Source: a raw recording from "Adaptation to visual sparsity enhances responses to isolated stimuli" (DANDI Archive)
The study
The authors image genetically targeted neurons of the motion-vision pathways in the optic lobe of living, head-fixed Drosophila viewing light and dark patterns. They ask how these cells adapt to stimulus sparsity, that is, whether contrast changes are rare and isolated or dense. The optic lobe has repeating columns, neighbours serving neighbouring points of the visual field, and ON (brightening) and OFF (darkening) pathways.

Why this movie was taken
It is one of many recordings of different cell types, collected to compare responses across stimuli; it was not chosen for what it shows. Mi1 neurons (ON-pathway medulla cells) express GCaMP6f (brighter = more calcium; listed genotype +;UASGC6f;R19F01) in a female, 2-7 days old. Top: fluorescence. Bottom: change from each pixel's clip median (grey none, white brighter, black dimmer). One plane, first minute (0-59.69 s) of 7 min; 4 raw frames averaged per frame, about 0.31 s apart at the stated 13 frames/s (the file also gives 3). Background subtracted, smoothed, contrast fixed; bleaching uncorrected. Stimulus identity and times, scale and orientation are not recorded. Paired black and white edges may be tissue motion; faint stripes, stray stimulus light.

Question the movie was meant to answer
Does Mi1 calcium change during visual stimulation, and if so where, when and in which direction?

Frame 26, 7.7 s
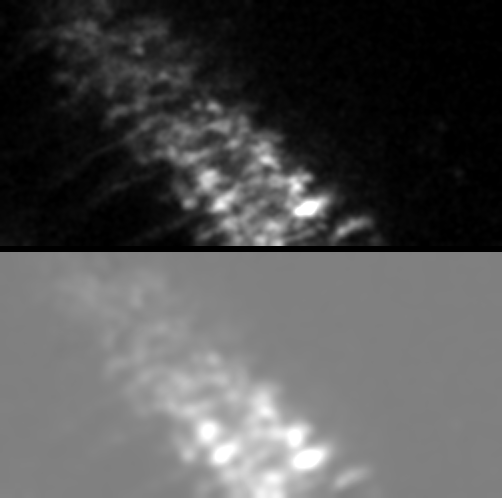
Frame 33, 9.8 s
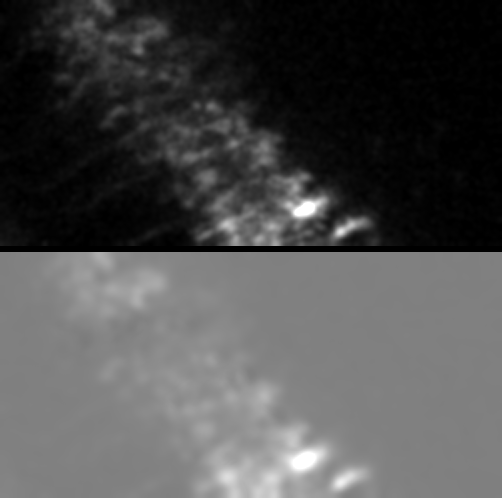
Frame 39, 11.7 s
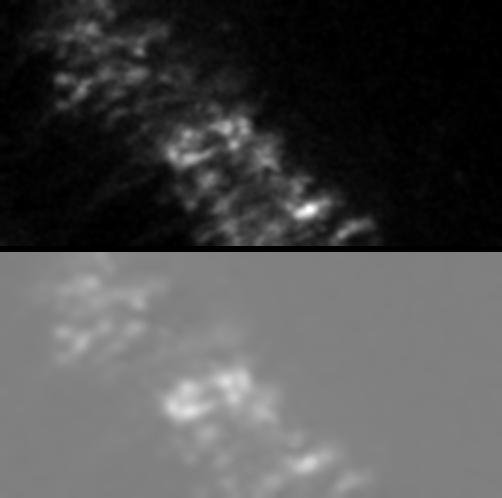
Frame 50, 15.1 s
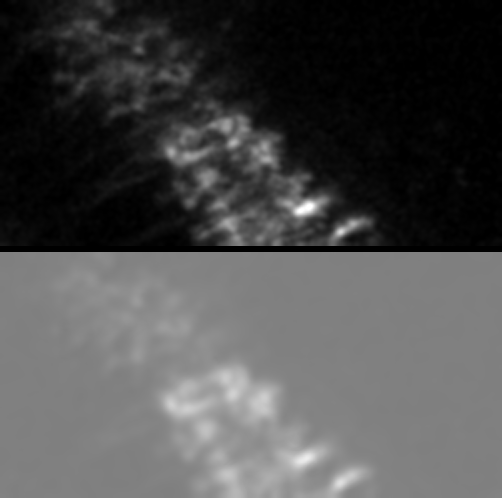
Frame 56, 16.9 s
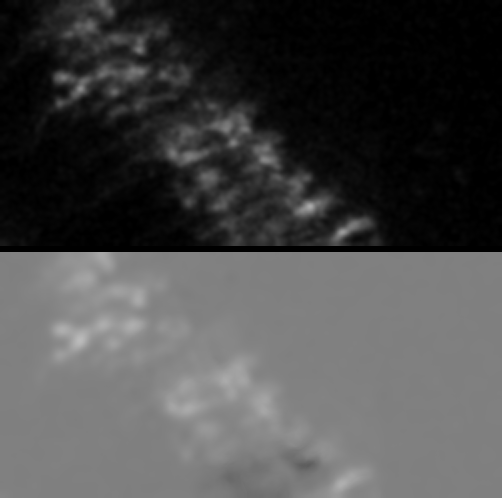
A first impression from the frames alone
Between-sweep activity falls while sweep responses persist. Frames: in the kymograph the brightest varicosity is almost continuously active from 7.7 to about 16 s and again to about 21 s, then breaks into short episodes separated by low gaps. A dimmer site in the same line is also near-continuous early and fainter later. Sweeps remain strong at 37.2, 44.3 and 56.0 s. Troughs after the first sweeps stay above median (8.3 s), whereas later ones fall below it (27.1, 33.8, 45.8, 51.1 s). Established: bleaching would lower sweep peaks as well. Inference: Mi1 or its inputs may adapt to continuing local contrast while preserving responses to the recurring element, which bears directly on the study's sparseness question. A local stimulus that became sparser or darker would look the same.

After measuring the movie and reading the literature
Brief early rise in fly Mi1 resting activity
In this fly, calcium between the recurring visual sweeps is raised from about 8 to 25 s and then stays lower while sweep peaks hold nearly the same height; one of two other flies with the same sweep timetable shows it clearly and the other hardly at all, and the cause is untested.

What could not be tested comes first: the stimulus log, the fly's state and the remaining six minutes are not available, so the cause is open.

Mi1 cells belong to the ON pathway of the fly medulla. The first reader saw their activity between recurring sweeps fade while sweep responses persisted, and suggested adaptation to local contrast.

The early elevation is real in this movie. From 7.7 s the between-sweep signal goes from 1855 to about 700 raw units [14], and 20 of 20 slices decline when the whole stretch is used [20]. The brightest varicosity is active for 8.6 s and 4.0 s, then never longer than 2.8 s [29]. The sequence recurs every 24.3 s [30]. At matched phase, five of five peaks lie within 0.90-1.11 of their partner, while three of four intervals fall to 0.53-0.63 and the fourth only to 0.92 [14]. Bleaching would lower both. Matched peak images correlate 0.95-0.98 [30] and displacement is small [19].

Two measurements correct the description. The quietest troughs are before 7.7 s [10]. And there is no decline after 26.5 s: 9 of 20 slices [30]. The event is a block of raised activity from about 8 to 25 s, not a gradual loss. Peaks also drift slightly down, and the increment over baseline falls in one of five pairs [14].

Among three flies with the same sweep timetable, two show the block. rec_16123867 goes from 3765 to 2369, though its peaks also fall, so bleaching may contribute [14,30]. rec_16123674 has strong sweeps and intervals of 652-792, with only a small decline [14,30]. The sweep-masked pattern does not repeat in the main movie; injected repeats show that a strong one would have been found and a weak one could be missed [14,30]. In rec_16123867 a weak repeat remains possible [14].

A single shared between-sweep stimulus therefore does not readily explain the activity. A non-repeating local stimulus, or one seen differently by each fly, still could. I put fly-dependent settling (internal state or luminance adaptation) slightly below even odds, and contrast adaptation at about 0.1, because no between-sweep contrast has been shown. Averaging four raw frames and taking the first minute could affect peak heights and hide later recurrences, but cannot create the block.

The nearest paper opened is Ketkar 2022 [26], which separates transient and sustained calcium components in L1 and cites rapid contrast adaptation in Mi1. What remains new is a short baseline elevation in two of three flies. The source paper was not available; its abstract does not report this [8]. The practical value is a caution that the first 25 s can differ between flies.

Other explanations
1. Unrecorded local stimulus, different or differently placed per fly, denser early. For: activity is patchy [20], identity unrecorded [8]. Against: shared sweep timetable but nearly silent intervals in one of three flies [10,14]; no strong repeat [14,30]. A non-repeating stimulus is not tested. About 0.25.
2. Adaptation to ongoing local contrast (first reader). For: intervals fall, peaks hold [14]. Against: no between-sweep contrast demonstrated; no further decline after 26.5 s (9 of 20 slices) [30]; rec_16123674 received the same sweep timetable without it. About 0.1.
3. Luminance adaptation after a screen change near 7.7 s. For: low signal in 3 of 3 flies just before [7]; the 4.3 s event is simultaneous across the main band, like a full-field change [19]. Against: absent in rec_16123674. Not separable from internal state; part of the favoured family.
4. Bleaching or focus loss. Against in the main movie: peaks -0.17 and intervals -1.43 log units [30]; matched peak images 0.95-0.98 [30]; early floor is lowest [10]. About 0.03. In rec_16123867 peaks fall too (-0.22, intervals -0.60 log units) [30], so part of its decline may be bleaching or drift.
5. In-plane motion. Main movie at most 1.6 raw px [19]; axial motion not measured directly. About 0.03.
6. Response ceiling (indicator or cell) holding peaks level. Not excluded; would not cause the floor change. About 0.2 as a contributor.
7. Averaging: 4 raw frames per frame (0.31 s) blurs and scatters peak heights, but cannot create a 17 s block.

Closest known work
Nearest opened: PMC8967382 (Ketkar 2022, passages [26]). L1, a main Mi1 input, has a transient contrast and a sustained luminance component in its calcium; the paper also says Mi1 adapts to contrast almost instantaneously, citing Matulis 2020. Same: transient and baseline components are separable in the ON pathway. Different: L1 rather than Mi1, controlled luminance steps. Left as new: only an early baseline elevation in Mi1 lasting about 17 s in 2 of 3 flies, cause unknown.
PMC7485980 (passages [27]): serotonin gradually raises L2 baseline calcium; different cell, drug applied.
PMC11450186 (passages [24]): luminance gain control in transmedullary neurons; no such Mi1 baseline effect in the passages read.
PMC7003801 (Matulis 2020): attempted, not in the open collection [25]; known only as cited in [26] and [24].
PMC3810598: search opening only [28]; octopamine alters responses of a fly motion-sensitive neuron.

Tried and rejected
- Progressive decline through the minute: rejected; no trend after 26.5 s (9 of 20 slices in the main movie, 10 of 18 in rec_16123867) [30].
- Repeat of the local pattern at 24.3 s: not found in 2 of 3 flies, weak at most in rec_16123867 [14]; sensitivity tested with injected repeats [30].
- Shared between-sweep time course: detrended correlations -0.38, 0.19, -0.37; shift-test p 0.05, 0.58, 0.05 [14]. Two are marginally negative and unexplained.
- rec_16123674 as a repeat: 16 of 20 slices decline and rank p is 0.036, but the change is 1.41 to 1.18 floor units, -0.17 log units [29,30]; not counted. It is the same sign, so it counts weakly against a strict absence.
- Exponential time constants of 17.0 and 17.8 s [20]: not relied on; the late segment is flat and the fit is meaningless in rec_16123674.
- Motion: first run failed on a library argument [15]; rerun is fine for the main movie, but rec_16123674 has shifts up to 6.4 px and rec_16123867 up to 2.9 px [19].
- rec_16123863: between-stimulus level does not fall (rho +0.62) but its stimuli differ, so no test [29].
- Seven-minute test: not possible with the first minute only.

